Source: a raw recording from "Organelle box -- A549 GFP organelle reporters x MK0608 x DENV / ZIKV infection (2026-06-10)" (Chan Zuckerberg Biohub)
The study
Live human lung adenocarcinoma A549 cells, each well carrying one GFP organelle marker and one mCherry virus reporter, were imaged with dengue, Zika or no virus, and with MK-0608, an inhibitor of viral genome replication, or its solvent DMSO.

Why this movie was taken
It is one of 16 fields of the Zika plus MK-0608 (30 uM) condition, well D4. The collection allows comparison with Zika plus DMSO and with uninfected wells with either treatment; fields of one well may overlap and are not independent replicates. Top left: GFP-SEC61B, marking endoplasmic reticulum (ER), a maximum projection that may not span the cells' whole depth. Top right: label-free phase, one plane. Bottom left: mCherry pAL17, a Zika translocation sensor; from general knowledge, such sensors are anchored in the ER and move into the nucleus once cut by the viral protease. Bottom right: merge, GFP green, mCherry magenta. Spinning-disk confocal, 0.352 µm per pixel, fixed contrast, gamma 0.7, bright parts can saturate; no bleaching, drift or focus correction. Four frames, 0, 6, 12 and 18 h after the first; filming began a few hours after virus addition, dose not given. Cells can move, divide or detach unseen between frames.

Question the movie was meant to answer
Do ER marker distribution, sensor location and cell appearance change over 18 h in virus-exposed, drug-treated cells, and in which cells?

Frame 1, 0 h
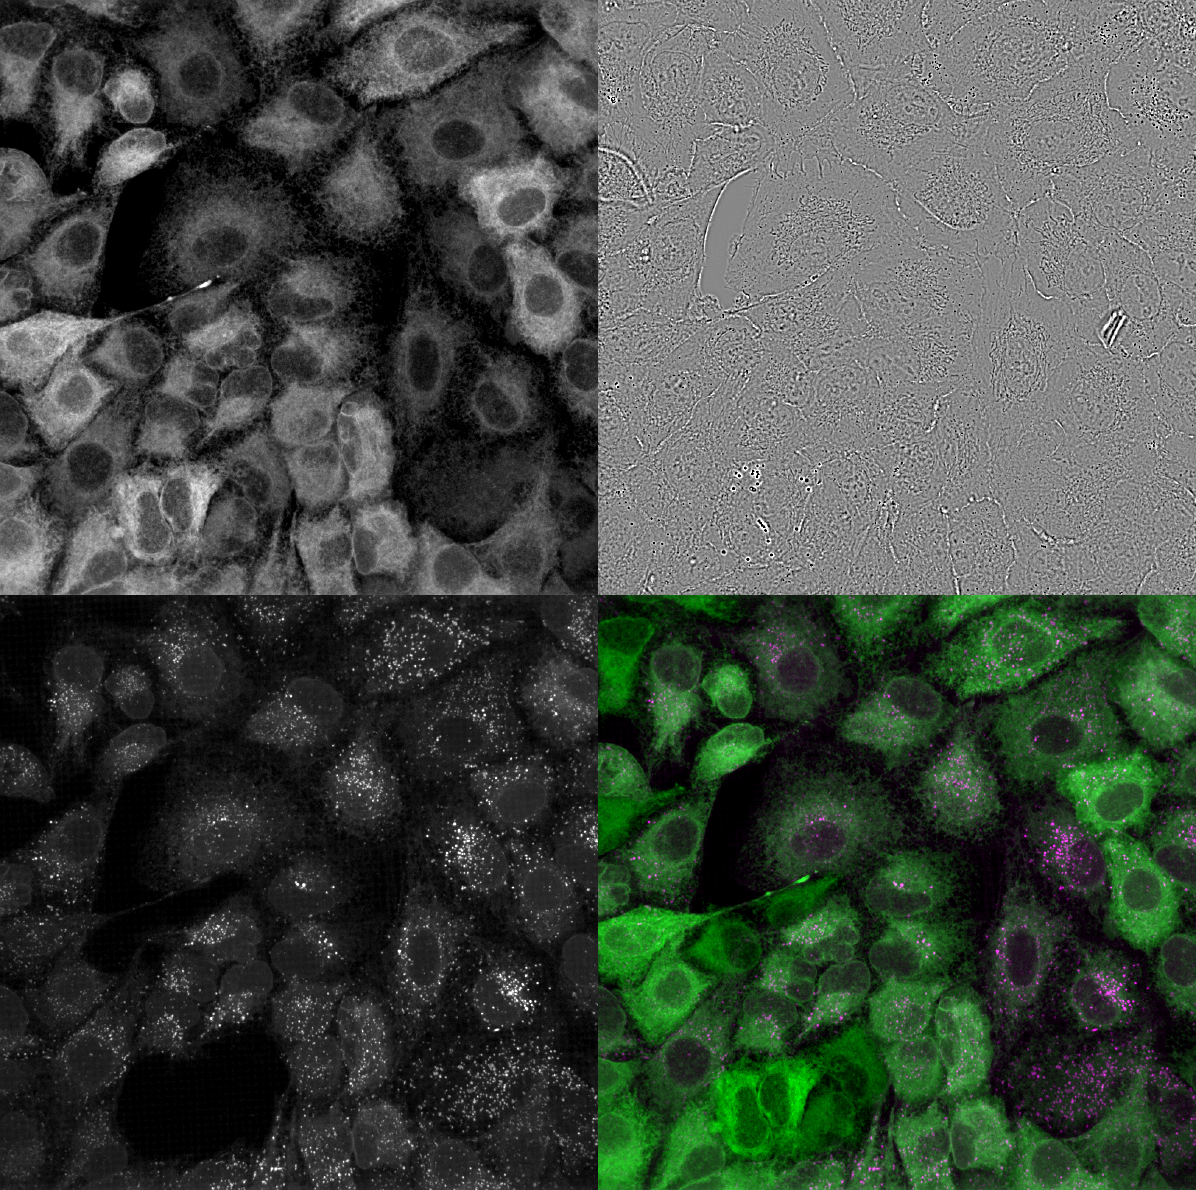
Zika virus builds its replication machinery on the endoplasmic reticulum of these A549 lung cells. There the incoming RNA genome is translated into a polyprotein, which the viral NS2B-NS3 protease helps cut, and new genomes are copied in membrane invaginations. In other work this gathers ER membrane beside the nucleus. SEC61B, part of the translocon, reports the ER's layout, while the sensor should release its mCherry part to the nucleus when the protease cuts it. MK-0608, a nucleoside analogue, should stop the viral polymerase copying RNA; the incoming genome could still be translated, but probably yields too little protease to detect.

At this start the ER looks ordinary in most cells: dense around the nucleus, continuous with the nuclear envelope, and thinning into a lacy periphery. Cells are spread and nearly confluent, and several have lobed or clustered nuclei. Marker level varies widely between cells. The sensor gives a faint cytoplasmic haze plus puncta, often clustered beside the nucleus, perhaps mCherry surviving in lysosomes or aggregates. Many nuclei carry weak mCherry, but none stands out as strongly filled, so this is probably reporter background, to be checked against uninfected wells. A few cells, including a bright SEC61B group, lack detectable sensor and cannot report protease activity.

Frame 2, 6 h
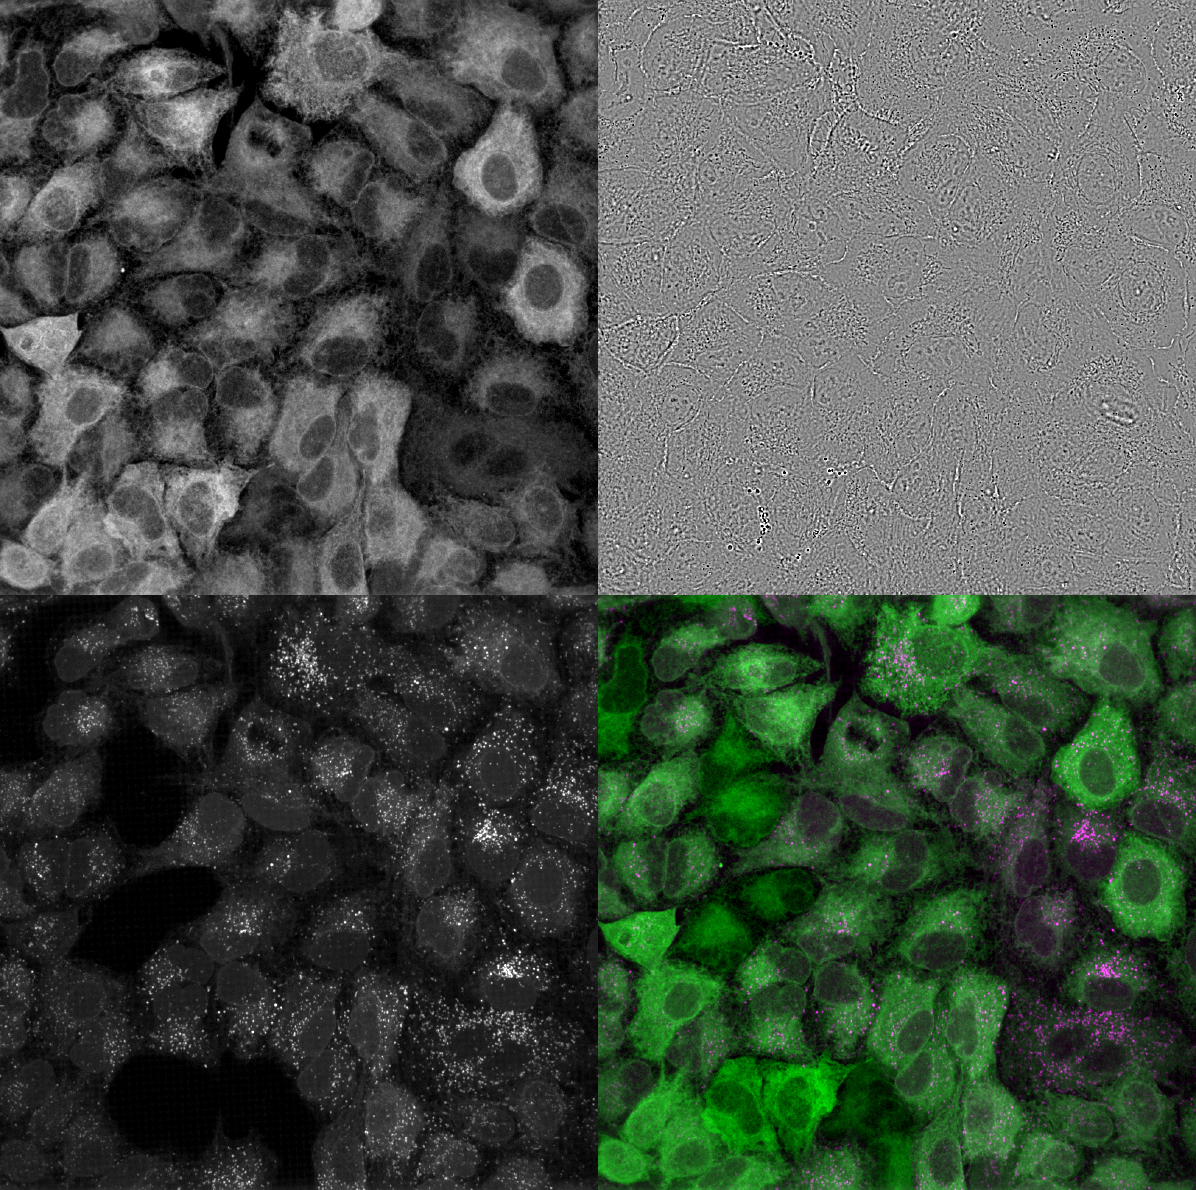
The A549 cells keep moving and packing together, with no sign yet that Zika protease has switched on the sensor. Neighbours have filled the open gap beside the large spread cell, whose identity is lost in the reshuffling, and smaller cells now crowd that area. Near a remaining gap, one cell has an irregular ER-free centre without a clear nuclear rim. It could be in mitosis, when the envelope breaks down and ER is excluded from chromosomes and spindle, but vacuoles are possible.

No nucleus has filled strongly with mCherry: nuclei are still about as bright as the cytoplasmic haze around them, and puncta stay cytoplasmic, including the dense clusters beside two nuclei. SEC61B still forms ordinary perinuclear-to-peripheral ER, without a consistent new juxtanuclear mass. In Zika fields given only DMSO, some nuclei have already filled by this time (roughly 15 to 30% of those measured) and ER masses have appeared. The silence here therefore fits MK-0608 holding back viral RNA copying, though each condition is one well and an unequal virus dose could also contribute. Sensor-negative cells still form a few separate groups over a similar share of the field; they remain uninformative about protease.

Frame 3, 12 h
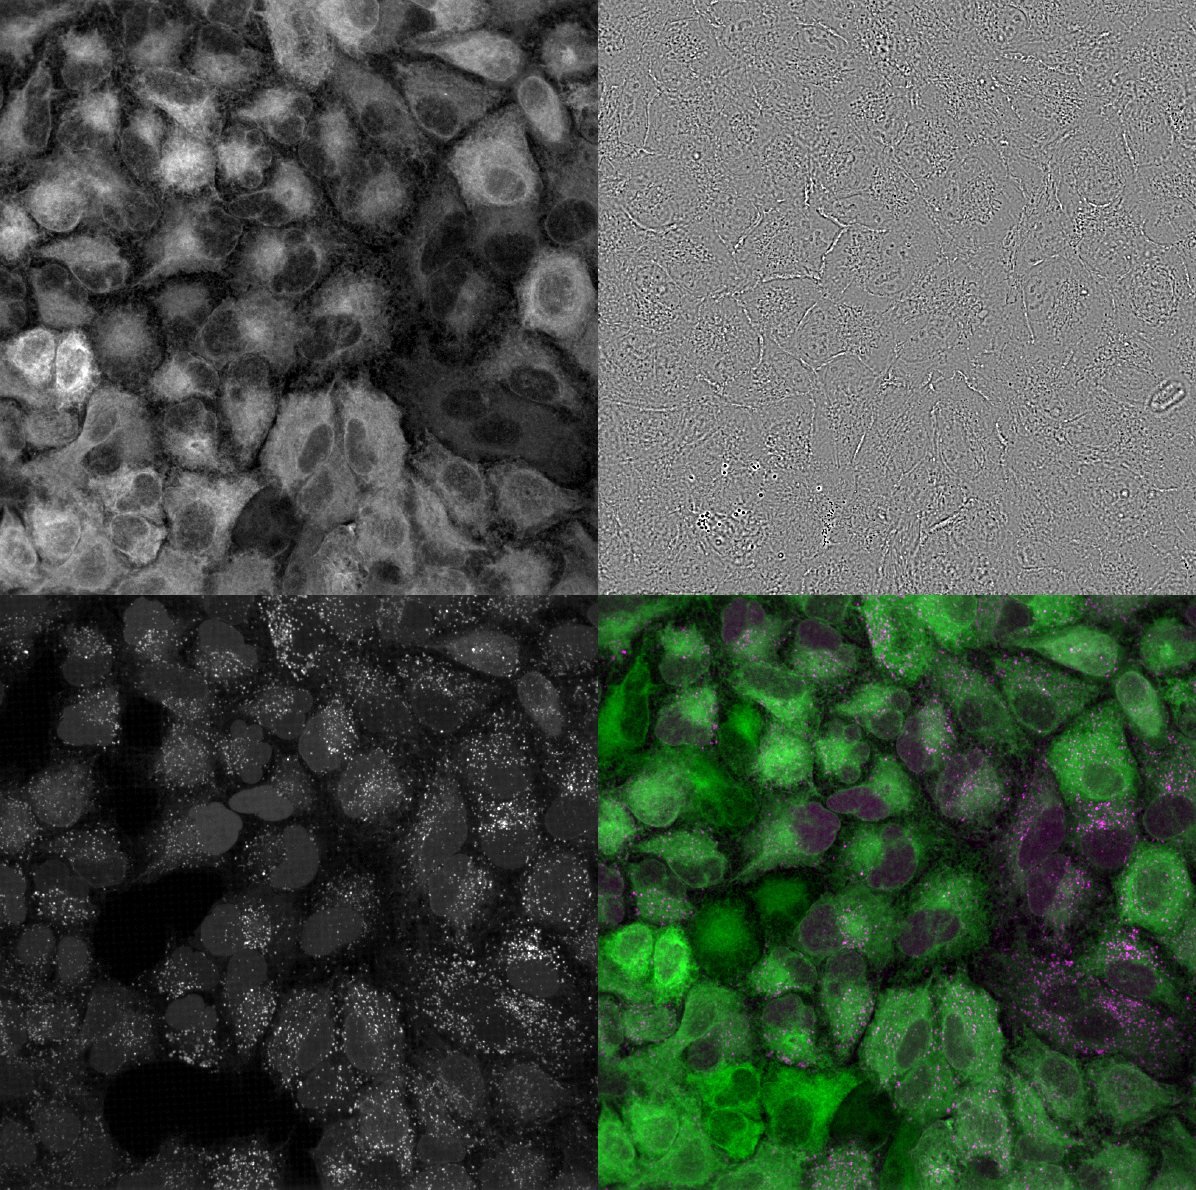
Zika protease now appears active in a subset of A549 cells. Several nuclei, especially in the centre and upper left of the field, have filled evenly with mCherry and now stand out from their cytoplasm, as expected if NS2B-NS3 has cut the sensor. About one in six measurable nuclei is now clearly brighter than its cytoplasmic haze, where none was at 6 h. In many of the same cells, SEC61B has gathered into a mass beside a displaced, indented or lobed nucleus, leaving a thinner periphery. This resembles the perinuclear compartments into which flaviviruses concentrate ER in other work (PMC10754076). Nearby sensor-negative cells also show concentrated ER, but cannot report cleavage.

The response is uneven: the bright paired cells lower in the field keep broad ER and nuclei scarcely above their haze, so they are probably uninfected or at an earlier stage. A bright pair lies near where one bright cell stood at the left; that cell already seemed to hold two nuclei, so a new division cannot be inferred.

Uninfected fields given the same drug show neither change as they crowd, so drug or crowding alone does not explain it. Inhibition by MK-0608 is therefore probably incomplete, but not absent: in Zika fields with DMSO most measured nuclei are already filled at this time, and this field looks more like those did at 6 h.

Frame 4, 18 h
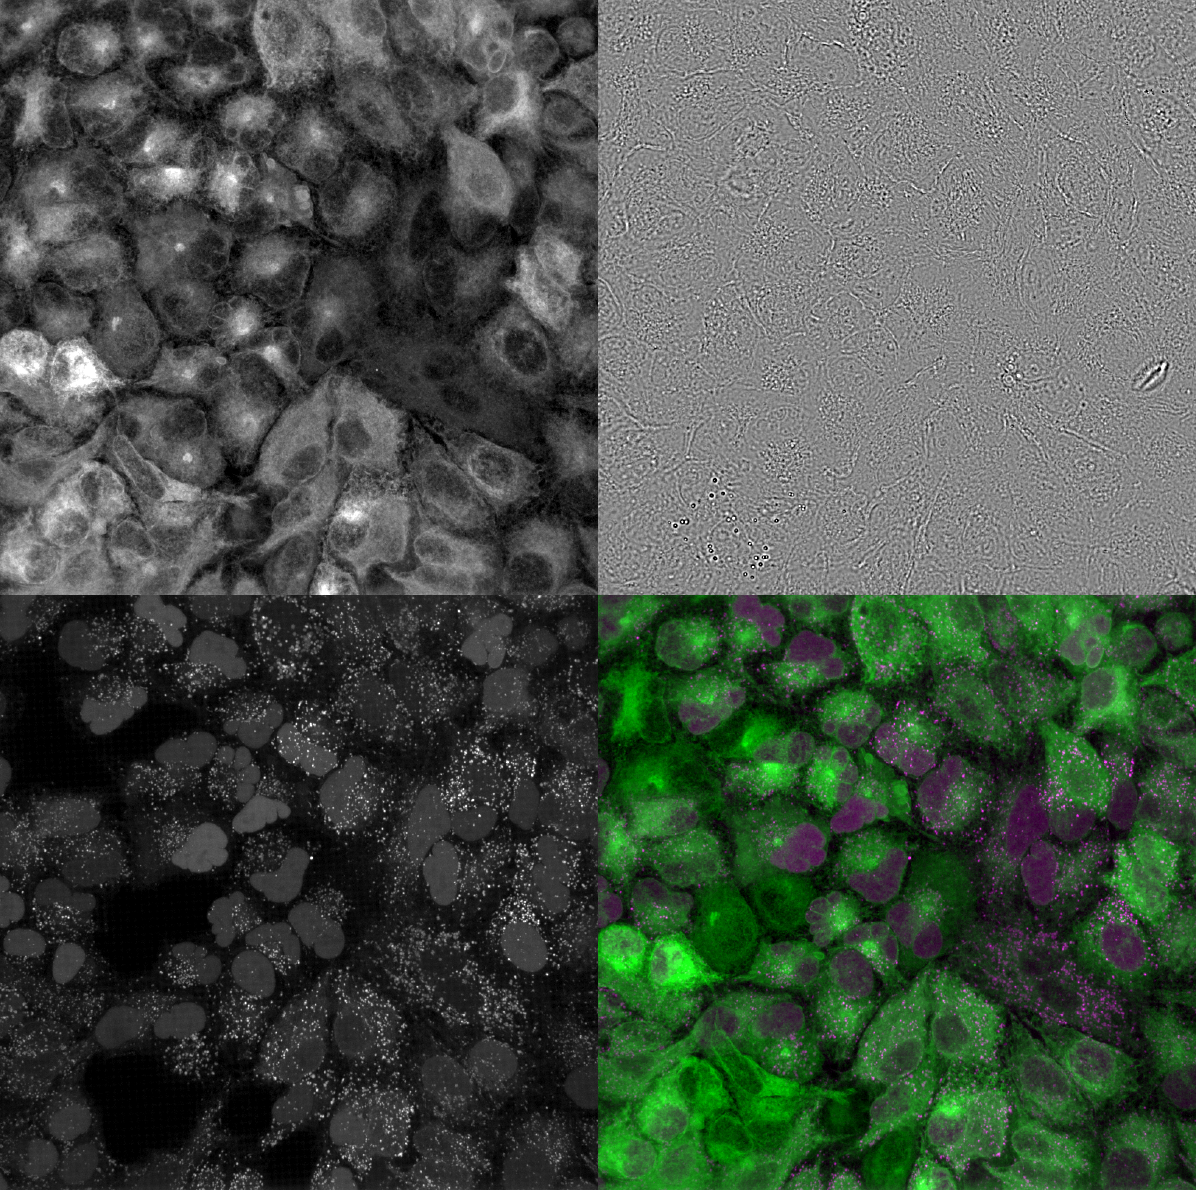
Zika protease activity has probably reached more A549 cells and built up in those already responding. Just over half of the measurable nuclei now stand out evenly in mCherry, including some toward the right side and the bright pair at the left that were weak at 12 h. The two strongest central nuclei have brightened about 1.6-fold while the haze around them has halved. Haze does not fade in uninfected wells, so sensor is probably moving from ER to nucleus rather than bleaching.

In many of these cells the ER has tightened from a broad juxtanuclear mass into a small, intense SEC61B focus, with the nucleus bent or lobed around it. In other work on Zika-infected A549 cells, replication membranes and modified ER cluster at the microtubule-organising centre (PMC13288479), and this may be happening here. Some lobing predates the response. Sensor-negative cells show similar foci, so the sensor is not causing them, though infection there remains unproven. Beside one strongly filled central nucleus, ER has become smooth with rounded SEC61B bodies at the cell edge. Such bodies are common late in Zika with DMSO, so this cell may be further advanced.

The paired cells in the lower middle keep spread ER, puncta and only weak nuclear signal, and the large, SEC61B-poor cell beside them keeps dark nuclei, so the response stays patchy. Phase shows no widespread rounding or detachment.

Continued spread argues against complete inhibition by MK-0608. The response is still behind Zika with DMSO, where about 70 to 90% of measured nuclei are filled, so the drug is probably slowing infection.

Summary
Zika virus copies its genome on ER membranes, where its NS2B-NS3 protease helps process the viral polyprotein. The same protease should free the sensor's mCherry part to enter the nucleus, while SEC61B reports ER layout. MK-0608 should block genome copying and so keep protease low.

At 0 h, most A549 cells had ordinary perinuclear-to-peripheral ER, weak nuclear mCherry and cytoplasmic puncta, as uninfected cells do. By 6 h, cells had moved and closed much of the open space, but neither marker showed a clear response. By 12 h, a subset (about 17% of measurable nuclei), mainly central and upper left, had evenly filled nuclei, and many had ER massed beside a displaced or indented nucleus. By 18 h, just over half of the nuclei were filled, the haze around responders had faded, and ER in several cells had condensed into small, intense foci. This sequence fits rising protease activity and ER remodelling despite the drug, but later than without it. Some cells kept spread ER and weak nuclei, and the layer stayed largely attached.

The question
Largely answered for this field. Sensor location and ER distribution both change between 6 and 12 h, and further by 18 h, often in the same cells. Responders lie mainly in the centre and upper left at 12 h, with more toward the right and lower left at 18 h. The lower-middle pair and the large SEC61B-poor cell beside it change little. Phase shows crowding but no widespread rounding or loss. Sensor-negative cells can report only ER change.

Uninfected fields, with drug or DMSO, show no comparable nuclear filling or ER condensation, so the changes depend on virus exposure. Two Zika fields with DMSO respond earlier: about 15 to 30% of measured nuclei were filled at 6 h, 65 to 80% at 12 h and 70 to 90% at 18 h, against 0, 17 and 56% here, and 0, 8 and 38% in a second drug field. MK-0608 therefore probably delays infection by roughly 6 h and does not stop it. Each condition is a single well with no dose given, so unequal infection could contribute, and infection is not proved cell by cell.

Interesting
1. Several cells, including sensor-negative ones, form one compact SEC61B focus by 18 h. It could be viral replication membrane gathered near the microtubule-organising centre, as an aggresome-like cluster reported in Zika-infected A549 cells (PMC13288479), or marker aggregation. The compared uninfected fields form no such set of foci, though one cell carries a bright dot from the start, so a virus-linked structure is favoured but its identity is uncertain. Stain for double-stranded RNA, NS3 and pericentrin.

2. Many responding nuclei are lobed or bent around the ER mass. The mass or altered microtubules may deform them, but lobing existed at 0 h, so confidence is moderate. Other work disagrees on microtubules: asymmetric clusters needed them in A549 cells (PMC13288479), whereas replication compartments elsewhere moved to the nucleus without them (PMC10754076). Measure nuclear shape in tracked cells at shorter intervals in all four conditions, and depolymerise microtubules.

3. Non-responders persist beside responders. They may have escaped infection, be delayed, resist through interferon, or retain more active drug. The patchiness is clear, its cause a guess; Zika with DMSO also leaves some non-responders, so the drug need not explain all of it. Fix at 18 h and stain for NS3, viral RNA and an interferon-induced protein; vary virus and drug dose, and add the drug at different times.

